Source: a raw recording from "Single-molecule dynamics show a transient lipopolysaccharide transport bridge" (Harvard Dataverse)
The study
The authors label one Lpt subunit at a time (LptA, B, C, D or E) in bacteria, inferred to be live Escherichia coli, and film single molecules. These proteins carry LPS from the inner to the outer membrane. Other recordings change LptC or inhibit LpxC.

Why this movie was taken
It is one of many fast recordings made to track each subunit in untreated cells. Yellow to white is LptD, the outer-membrane barrel (tag and exact dye unknown). Blue is cell bodies, from one inverted phase-contrast still taken about 39 s earlier and repeated in every frame, so it cannot show change and may be slightly offset. TIRF lights only the side of each cell next to the coverslip. One panel: 150 frames, 0.10 s apart, 0 to 15.2 s, the start of a 51 s recording; a spot-rich 30.7 µm square, 0.080 µm per pixel. No stimulus. Smoothed, static background subtracted, fixed contrast (brightest objects saturate), no bleach or drift correction. Spots may also vanish by bleaching, blinking or leaving the lit zone; some may be dye on the glass.

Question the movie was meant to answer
Where are the labelled LptD spots, do they move, and how long does each stay visible?

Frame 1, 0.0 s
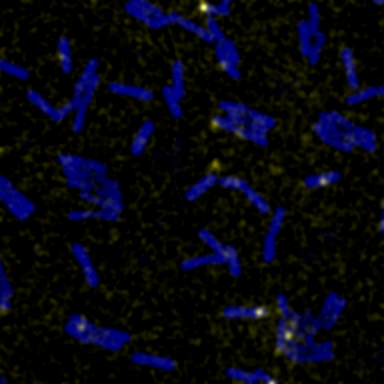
These rod-shaped bacteria, presumably *E. coli*, keep LPS in the outer leaflet of their outer membrane, where it helps block many toxic compounds. From other work, LPS is finished at the inner membrane, where LptB hydrolyses ATP to power its extraction by LptFG with LptC. It then moves along a periplasmic bridge of jellyroll domains, through LptA, to LptD [PMC9972910]. LptD is a β-barrel plugged by LptE, and it inserts LPS into the outer leaflet. The movie asks whether individual LptD molecules stay put or wander. Outer-membrane barrels usually move little because they are packed among LPS and other proteins (the barrel FepA stays within about 0.18 µm [PMC5147803]), and a bridge to the inner membrane might hold LptD further.

At the start, untreated cells show only sparse LptD signal. The brightest spot sits against a cell end in the upper chain, where several labels or a stuck particle are both possible. One isolated rod carries a bright spot near a pole, another has one close to mid-cell, a few clusters contain one or two, and one pole of the central cluster is lit more weakly. Most cells have only faint signal, probably because few LptD molecules are labelled, unbleached and on the lit side, not because they lack this essential protein. Each spot could be one molecule or several. A dim patch nearly 1 µm from the curved chain may be dye on the glass or a cell displaced since the phase still. Mobility cannot be judged yet.

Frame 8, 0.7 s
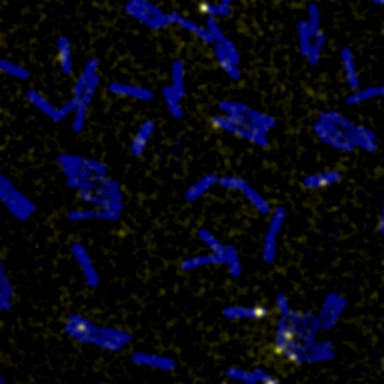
The labelled LptD that can be followed stays put. Over 0.7 s the spot against the cell end in the upper chain, the one near the isolated rod's pole, the one close to mid-cell in another rod and the one in the lower-left cluster each keep their position to within about 0.1 µm. The lower-left one goes almost dark for a single frame at 0.5 s and is back at 0.6 s, as a blinking dye on a stationary molecule would. A protein diffusing freely at 0.2 µm²/s, plausible for an inner-membrane protein, would typically wander about 0.7 µm in this time. These molecules are therefore probably confined, as expected of an outer-membrane barrel. Crowding by LPS and other proteins would look the same as tethering by a bridge, and so would dye stuck to the glass beneath a cell.

At the margin of the large cluster, two spots brighten in place and persist, more likely labels recovering from a dark state or entering the lit zone than new LptD being assembled. The off-cell spot brightens, then vanishes between 0.2 and 0.4 s without visibly travelling, which fits a dye on the glass bleaching, blinking or detaching.

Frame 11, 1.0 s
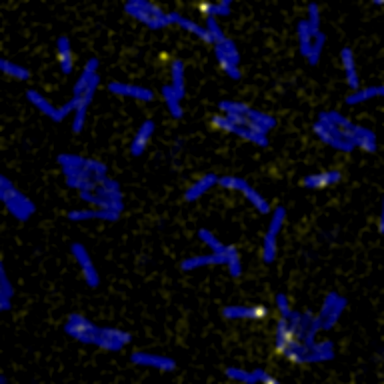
LptD still shows confinement rather than wandering. The spot near the isolated rod's pole, the one close to mid-cell in another rod and those at the margin of the large cluster remain within about 0.1 µm of where they were, so they have now held for a full second.

The labelled LptD in the lower-left cluster behaves differently: it dims sharply between 0.7 and 0.8 s, leaving only weak signal at that site by 1.0 s. No matching spot appears beside it, so the dye probably bleached or blinked, rather than the barrel moving away. A one-frame drop is what a single dye would give, though one drop in noisy signal cannot prove it. Visible lifetime here therefore measures the dye, not how long LptD stays in its bridge.

At 1.0 s a compact spot appears about 1 µm beyond the nearest cell end, probably dye landing or switching on at the glass. This shows that staying still does not by itself identify membrane-bound LptD.

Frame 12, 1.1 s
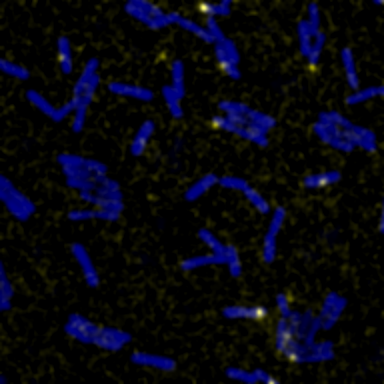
LptD again changes in visibility rather than position. The molecules near the isolated rod's pole and close to mid-cell in another rod stay within about 0.1 µm, still consistent with confinement in the outer membrane. At the margin of the large cluster, one site remains bright, but a neighbouring one fades to near background in a single 0.1 s step without a spot appearing alongside. Bleaching or blinking is the likeliest cause, though noise could exaggerate one drop.

The compact spot off the cells at 1.0 s has already faded to a faint patch. Such a brief signal fits dye touching the glass or blinking there better than a stable membrane protein.

The signal at one pole of the central cluster, lit since the first frame, flickers brighter without moving, so it joins the longer-lived candidates for polar LptD, although dye stuck beside the cell would look the same. A spot also appears just past a cell tip in the ring-shaped group. It could be LptD, given the possible offset of the older phase still, or dye beside the cell. One frame cannot decide, and 0.1 s is far too short to suggest newly made LptD.

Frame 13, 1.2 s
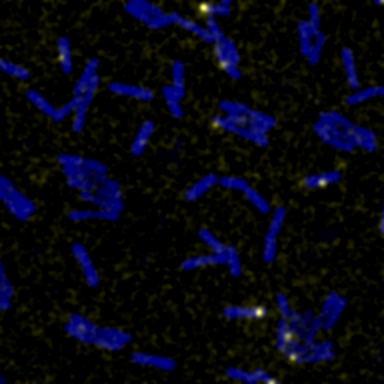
LptD stays confined while its labels flicker. The molecules near the isolated rod's pole and close to mid-cell in another rod still hold position to within about 0.1 µm, as does the brightest site at the margin of the large cluster. About 1.7 µm from that site, inside the cluster, signal that was weak and diffuse at 1.1 s is now compact. A label brightening in place, or noise easing, explains this better than an outer-membrane barrel crossing that distance in 0.1 s. It shows that a one-frame dimming need not mean bleaching. The other margin site, lost at 1.1 s, stays dark, so bleaching or a longer dark state remains possible there.

The signal just beyond the tip in the ring-shaped group is gone, with no spot nearby, so it was probably brief dye contact or a blink. At the pole of the central cluster the signal persists near its starting brightness, unmoved, which keeps polar LptD possible, though dye stuck beside the cell would look the same.

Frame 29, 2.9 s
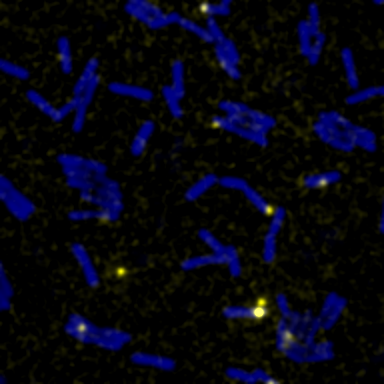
LptD remains confined. The molecules near the isolated rod's pole and close to mid-cell in another rod have now stayed within about 0.1 µm for 2.9 s, when free diffusion at 0.2 µm²/s would typically carry them about 1.5 µm. This still cannot separate crowding from tethering. The polar signal roughly doubles between 2.2 and 2.5 s and stays high. Its centre shifts by no more than about 0.03 µm, so probably a second label switched on at the same site, although a move closer to the glass could also brighten it.

In the lower-left cluster, bright signal returns at its old site from about 1.8 s, so the earlier loss now looks more like blinking than bleaching, although a second LptD at that site could do the same. The lower site in the large cluster fades between about 2.2 and 2.8 s without visibly travelling.

By 2.9 s three bright spots have appeared: one well away from any cell, one beside the isolated rod and one at a cell tip in the curved chain. The first is probably dye landing or switching on at the glass, which makes the other two doubtful as LptD.

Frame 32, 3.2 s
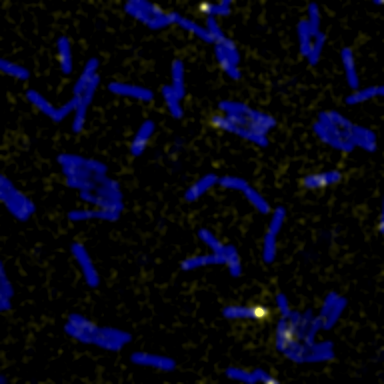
LptD that was already being followed stays in place, while the three newcomers vanish within 0.3 s. The spot beside the isolated rod is gone by 3.0 s. The one far from any cell and the one at the tip in the curved chain both weaken at 3.1 s and are lost by 3.2 s without travelling. Because the tip signal fades much like the cell-free one, it is more likely brief dye contact or blinking at the glass than outer-membrane LptD. The half-bright frame may simply mean the dye went dark partway through an exposure.

In the lower-left cluster, the returned signal dims at 3.0 s and disappears by 3.2 s, with no spot appearing alongside. A second loss at one site fits a blinking label on a confined LptD, or successive labels there. The spot at the isolated rod's pole outlasts these, so it may hold several labels, but its saturated display could hide stepwise losses.

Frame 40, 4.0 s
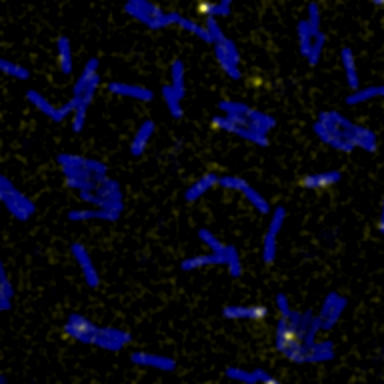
LptD at the isolated rod's pole loses most of its signal abruptly between 3.5 and 3.6 s, yet weaker light persists within about 0.1 µm of the same place through 4.0 s. The loss removes the extra light that came on near 2.4 s and leaves the site somewhat below its brightness at the start. No equally bright spot appears elsewhere on the cell, so probably one or more dyes bleached or blinked rather than a barrel leaving. A sharp gain and a sharp loss about 1.1 s apart support an additional label at this site, probably on neighbouring LptD, although changing states of one dye are possible and display saturation prevents exact counting.

In the lower-left cluster, signal is back at its old site by 3.3 s and persists, flickering. This second return strengthens the case for blinking on a confined LptD, though successive labels remain possible.

The mid-cell LptD in the other rod holds still while light near that cell's pole brightens at 3.6 s and then weakens, probably a second flickering label. A spot at the upper-right cell appears at 3.5 s and is gone by 3.9 s without travelling, too brief to separate LptD from dye on the glass.

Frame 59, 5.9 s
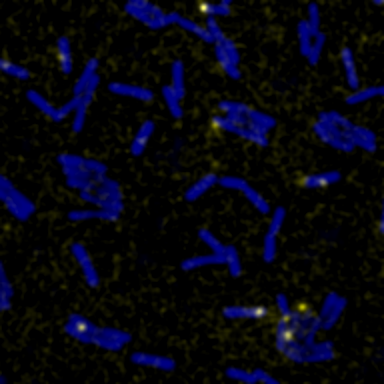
LptD remains confined while its labels switch between bright and dim. The molecules near the isolated rod's pole and close to mid-cell in another rod have held within roughly 0.1 µm for 5.9 s, when free diffusion at 0.2 µm²/s would carry a molecule about 2 µm, a large part of a cell length. The light at the isolated rod's pole is back to its starting level by about 4.4 s, but the extra light seen from 2.4 to 3.5 s does not return, so that label probably bleached or went dark.

In the lower-left cluster, signal fades at 4.3 and 4.9 s, yet returns to the same place each time, favouring blinking on confined LptD over replacement.

The large cluster's main site roughly doubles at 4.6 s and falls back by 5.1 s. Its centre shifts by a little under 0.1 µm while it is bright, so an additional label probably lit up close beside the first. In the left-hand cluster, one very bright spot lasts only from 4.5 to 4.6 s, and another shows from 4.7 to 4.9 s. These could be blinking LptD, but a cell-free spot elsewhere holds still from 4.3 to 5.0 s, so brief dye at the glass is as likely.

A spot appears at about 5.5 s on the large cluster's edge. It is still present when light appears about 1.5 µm away between cells at 5.7 s, so the second is probably separate dye rather than LptD that moved.

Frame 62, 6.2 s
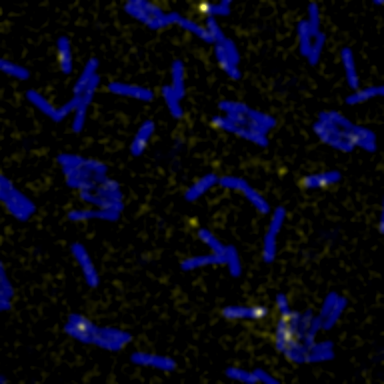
LptD at the followed sites stays confined while its labels flicker. The molecules near the isolated rod's pole and close to mid-cell in another rod hold position to within about 0.1 µm, and so does the one in the lower-left cluster, which dims at 6.0 s, recovers at 6.1 s and weakens again. Such fast reversals look more like blinking or noise than LptD leaving and being replaced.

At the large cluster, the light between cells stays put, fades at 6.1 s and is gone by 6.2 s, about half a second after it appeared, while the edge spot 1.5 µm away persists throughout. This supports two separate dyes rather than one moving LptD. The cluster's main site weakens and looks more smeared by 6.2 s, but neighbouring labels or noise could spread it without any molecule moving.

Two spots appear off the cells at 6.2 s, one about 1 µm beyond a cell tip in the three-cell group. Both are probably dye at the glass.

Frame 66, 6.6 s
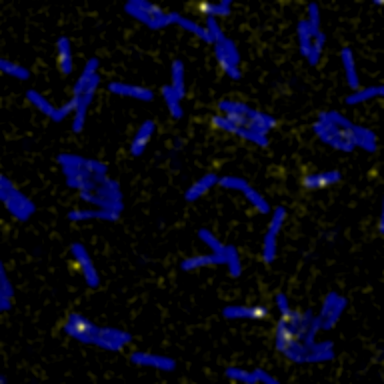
LptD at the followed sites stays confined. Signal at the isolated rod's pole flickers a little brighter at 6.5 s, within about 0.1 µm of its old place. It remains in the range it has held since about 4.4 s, well below the level of 2.4 to 3.5 s, so the label lost at 3.5 s has not visibly come back. The molecules at mid-cell in the other rod and in the lower-left cluster also hold still. At the large cluster, the upper edge spot flares at 6.4 s and fades back without moving, and the main site looks compact again, so its smearing at 6.2 s needs no molecular movement.

Beyond the cell tip in the three-cell group, the off-cell spot lasts through 6.3 s and is gone by 6.4 s without reaching the cell, as expected of brief dye at the glass. The other brightens in place at 6.4 s, then fades. At 6.6 s a new spot lies just beside a left-hand rod; dye on the glass is likely, but a small offset of the phase still leaves LptD possible.

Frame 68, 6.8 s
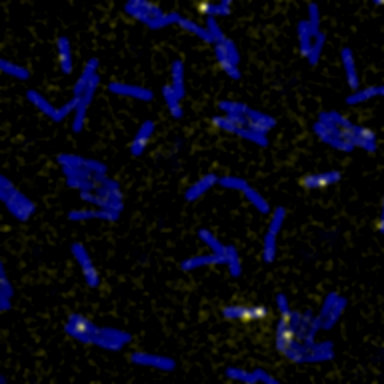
LptD signal at the isolated rod now comes from two sites at once: the polar spot stays within about 0.1 µm of its place while a second bright spot develops about 1.1 µm away along the cell. Because both are visible together, the polar molecule did not travel there. Weak light already marks the second site at 6.7 s and strengthens by 6.8 s, probably as another label switches on or enters the lit zone. It lies at the cell's edge with a faint haze nearby, so dye arriving at the glass remains possible, and it appears far too fast to suggest newly assembled LptD.

The molecules near mid-cell in the other rod and in the lower-left cluster remain confined. The large cluster's main site looks smeared at 6.7 s and compact again at 6.8 s, as before. The spot beside the left-hand rod is lost by 6.7 s without moving, favouring brief dye at the glass over stable LptD.

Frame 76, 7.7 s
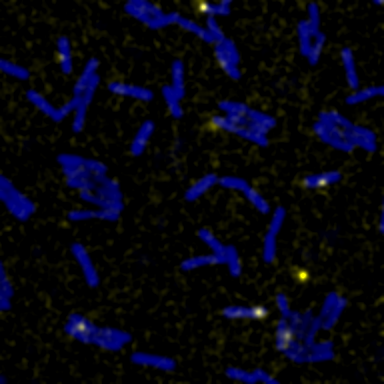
LptD at the isolated rod's pole holds its place and stays bright, while the second site along that cell is lost between 6.8 and 6.9 s and does not return by 7.7 s. It was visible for only about 0.2 s and lay at the cell's edge, so brief dye at the glass now seems likelier than the label switching on that I suggested, although blinking LptD remains possible. The LptD molecules at mid-cell in the other rod and in the lower-left cluster also stay within about 0.1 µm.

A spot on a cell of the right-hand cluster, lit from 6.8 s, holds still and vanishes after 7.2 s. Its half-second life on a cell fits a blinking or bleaching label on LptD, but is too short to exclude dye at the glass.

At the large cluster, the upper edge spot goes dark for one frame at 7.0 s, is brightest at 7.3 s and is lost between 7.5 and 7.7 s without travelling. Such all-or-none changes fit a single dye. The main site dips at 7.3 s but otherwise flickers independently, which argues against a shared focus shift.

A compact spot appears at 7.7 s roughly 2 µm from any cell, again probably dye at the glass.

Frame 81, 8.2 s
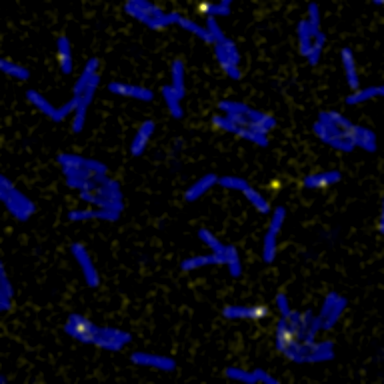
LptD at the followed sites stays confined, with no sustained displacement through 8.2 s. The molecules at the isolated rod's pole, mid-cell in the other rod and in the lower-left cluster hold to within about 0.1 µm. So does the large cluster's main site, which turns compact and brighter by 7.8 s. The lower-left signal smears at 7.9 s and is sharp again by 8.1 s, which fits noise or neighbouring labels better than movement.

The cell-free spot of 7.7 s is gone one frame later. At 8.2 s another appears over 1 µm from the curved chain, about 7.6 µm from the first after several dark frames, so these are probably separate dyes at the glass. A spot on the left-hand cluster's edge, distinct only at 7.9 s, is similarly brief and stays ambiguous.

Sites seen repeatedly for seconds on cells are therefore better LptD candidates than one-frame spots, although firmly stuck dye could also persist.

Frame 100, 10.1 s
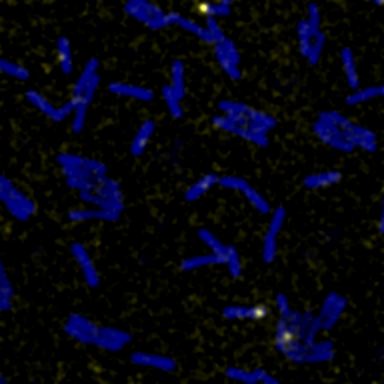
LptD remains confined at the isolated rod's pole and at the large cluster's main site, both within about 0.1 µm of their earlier places after 10.1 s. Free diffusion at 0.2 µm²/s would by now carry a molecule about the length of a cell.

The lower-left LptD signal, steady through 9.7 s, disappears in a single 0.1 s step and is still absent at 10.1 s, with no matching spot alongside. It has returned before, so a dark state is as plausible as bleaching. In the other rod, the mid-cell signal falls to about half near 8.7 s and stays low through 10.1 s without moving. A partial loss at a fixed place suggests that one of several labels there went dark, rather than LptD leaving.

The central cluster's polar signal brightens near 8.8 s and fades in place.

About 2 µm below the lower-left cluster, a cell-free spot is lit from 8.9 s and is still there at 10.1 s, flickering at one place. Dye on the glass can therefore probably hold for more than a second, so short-lived immobile spots on cells remain weak evidence for LptD.

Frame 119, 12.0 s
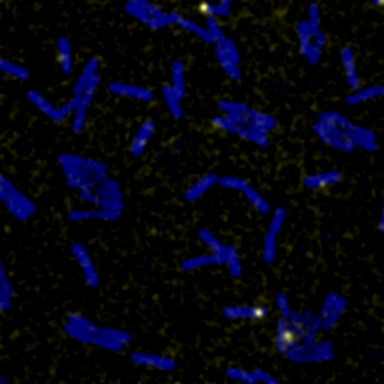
LptD remains confined while its labels switch on and off. In the rod with the mid-cell site, signal returns by 10.4 s, stays bright to about 11.5 s, then falls back to the lower level, all at the same place. This supports my earlier reading of a label switching rather than LptD leaving. LptD at the isolated rod's pole also holds still. The large cluster's main site nearly doubles from 11.2 to 11.9 s and then falls back, its centre shifting by only about 0.03 µm, as if another label at the same spot lit for most of a second.

At the edge of a cell in the upper chain, a weak signal present since the start brightens at 10.7 s, weakens, brightens again at 11.7 s and is close to background at 12.0 s without moving, as blinking labels on confined LptD would. The lower-left site shows no return at its old place, and a bright spot at that cluster's edge at 11.6 s lasts one frame.

The cell-free spot below the lower-left cluster stays lit, flickering, until 11.6 s, about 2.7 s in all, then vanishes. Neither a life of seconds nor a return to one site is therefore proof of LptD, because dye on the glass probably does both.

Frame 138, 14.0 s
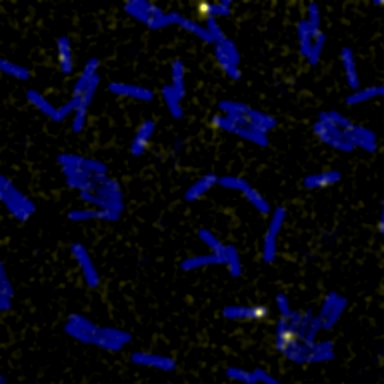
LptD at the isolated rod's pole and at the large cluster's main site stays confined, each within about 0.1 µm of its place at 14.0 s, when free diffusion at 0.2 µm²/s would typically have carried a molecule over 3 µm. The bright spot against a cell end in the upper chain also holds, as it has since the first frame, with no sign of bleaching. Such steadiness needs many labels or a firmly stuck particle.

In the short rod below the right-hand cluster, which carries the mid-cell site, signal looks spread over one half of the cell at 12.6 s, then is compact again at its old site by 14.0 s. Several flickering labels or noise explain this better than a barrel leaving and returning. The central cluster's polar signal keeps flickering in place, weaker than at the start.

A spot in the right-hand cluster stands out only at 13.1 s. Meanwhile the cell-free site below the lower-left cluster lights again from 12.2 to 12.9 s, and several other brief spots appear away from cells between 13.0 and 13.9 s. These are probably dye at the glass, so the spot in the right-hand cluster cannot be assigned to LptD.

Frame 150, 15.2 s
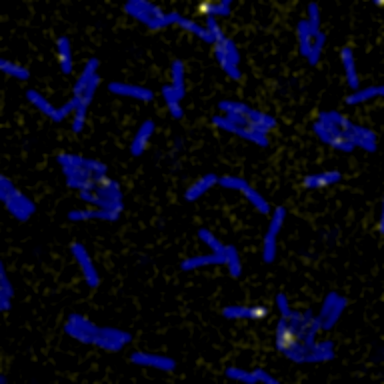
LptD at the isolated rod's pole and at the large cluster's main site remains confined, still within about 0.1 µm after 15.2 s. The cluster signal weakens at 14.6 s and looks broader at 15.2 s, which fits neighbouring labels flickering, as before. In the short rod below the right-hand cluster, light spreads along the cell at 14.2 s and is compact again by 14.4 s, too fast and reversible to suggest LptD leaving.

The central cluster's polar signal flickers and is weak at 15.2 s, too late to tell a loss from another dip, while single spots stand out in the left-hand and right-hand clusters, too late to test for persistence. Cell-free spots at 14.2, 14.8 and 15.1 s are each visible only briefly, probably dye at the glass.

Overall, every well-followed site that lasts the whole movie lies on or against a cell, although cells cover only about a seventh of the field. This favours nearly immobile LptD over dye scattered on the glass. Brief bright spots, in contrast, fall on cells no more often than that share predicts. Stillness cannot separate bridge tethering from outer-membrane crowding or firmly stuck dye, and blinking means visible lifetime is not bridge lifetime. Comparison with the LptC and LpxC recordings would help.

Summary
From other work, LptB's ATP hydrolysis drives LPS out of the inner membrane and along a periplasmic bridge, through LptA, to LptD [PMC9972910]. This barrel, plugged by LptE, inserts LPS into the outer leaflet. Only LptD's position and label brightness are visible here, not LPS transport or bridge assembly.

From 0.0 to 15.2 s, LptD candidate sites near the isolated rod's pole, at mid-cell in another rod, in the large cluster and against a cell end in the upper chain stay fixed. The mean-square displacement of these sites does not grow clearly between 0.1 and 10 s, so any movement is hidden below a precision of about 0.02 to 0.05 µm. Brightness is less steady. The isolated rod's polar signal doubles from 2.4 to 3.5 s, then returns to its starting level by about 4.4 s. The large cluster's main site nearly doubles twice, near 4.6 to 5.0 s and 11.2 to 11.9 s. The lower-left cluster's signal disappears and returns several times, is steady from about 5.4 s and is lost in one step between 9.7 and 9.8 s. Such changes probably reflect blinking, bleaching or several labels. Cell-free spots, as at 6.2 and 8.2 s, are probably dye at the glass; one flickers at a single place from 8.9 to 11.6 s. Nothing shows newly made LptD being inserted.

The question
The movie answers it partly. Candidate LptD appears at a few poles, mid-cell and within clusters. Comparing the first and last second shows at least six on-cell sites still in place, so signal there is nearly immobile, although the same molecule need not produce it throughout. I saw no convincing travel, but fast LptD could blur into background. In a companion recording, labelled LptC spots do move, their mean-square displacement rising from about 0.03 to 0.14 µm² between 0.1 and 1 s, so the stillness here is not a limit of the method. Visibility ranges from one or two 0.1 s frames to the full 15.2 s, which is a minimum because these sites were already lit at the start and still lit at the end. Blinking, multiple labels and bleaching prevent converting this to bridge lifetime.

Which spots are LptD is less certain. Every followed site lasting the whole movie lies on or against a cell, which favours LptD, whereas brief bright spots fall on cells no more often than the cells' share of the field, so many are probably dye. In another LptD recording of the same day, however, several spots more than 1 µm from any cell also last 15 s, so stuck dye can be just as persistent. Stillness cannot separate tethering from crowding: the barrel FepA, which has no such bridge, is also confined, within about 0.18 µm [PMC5147803].

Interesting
1. Some bright sites may hold several LptD molecules. The isolated rod's polar signal gains and loses about one starting level of light at the same place, and the large cluster's site shifts by a little under 0.1 µm when it first doubles, as if a neighbouring label lit up. This could mean local clustering of barrels. Confidence is low because the display saturates and one dye can have several states. Step-counting on raw intensities, with a single-dye standard, would test it.

2. Two long-lived signals lie at or near cell ends: the isolated rod and the upper chain. In *E. coli*, other outer-membrane barrels are inserted mainly at division sites, so old ones collect toward the poles [PMC9242858]; LptD might follow. Confidence is low, with so few sites and a possibly stuck dye. Pulse-chase labelling of LptD with a cell-wall growth marker, across many cells, would show whether old poles are enriched.

3. Cell-free spots could include outer-membrane vesicles carrying LptD, although dye at the glass is likelier. Confidence in vesicles is very low. Imaging an untagged strain after the same labelling, cell-free medium and a second outer-membrane marker would distinguish them.

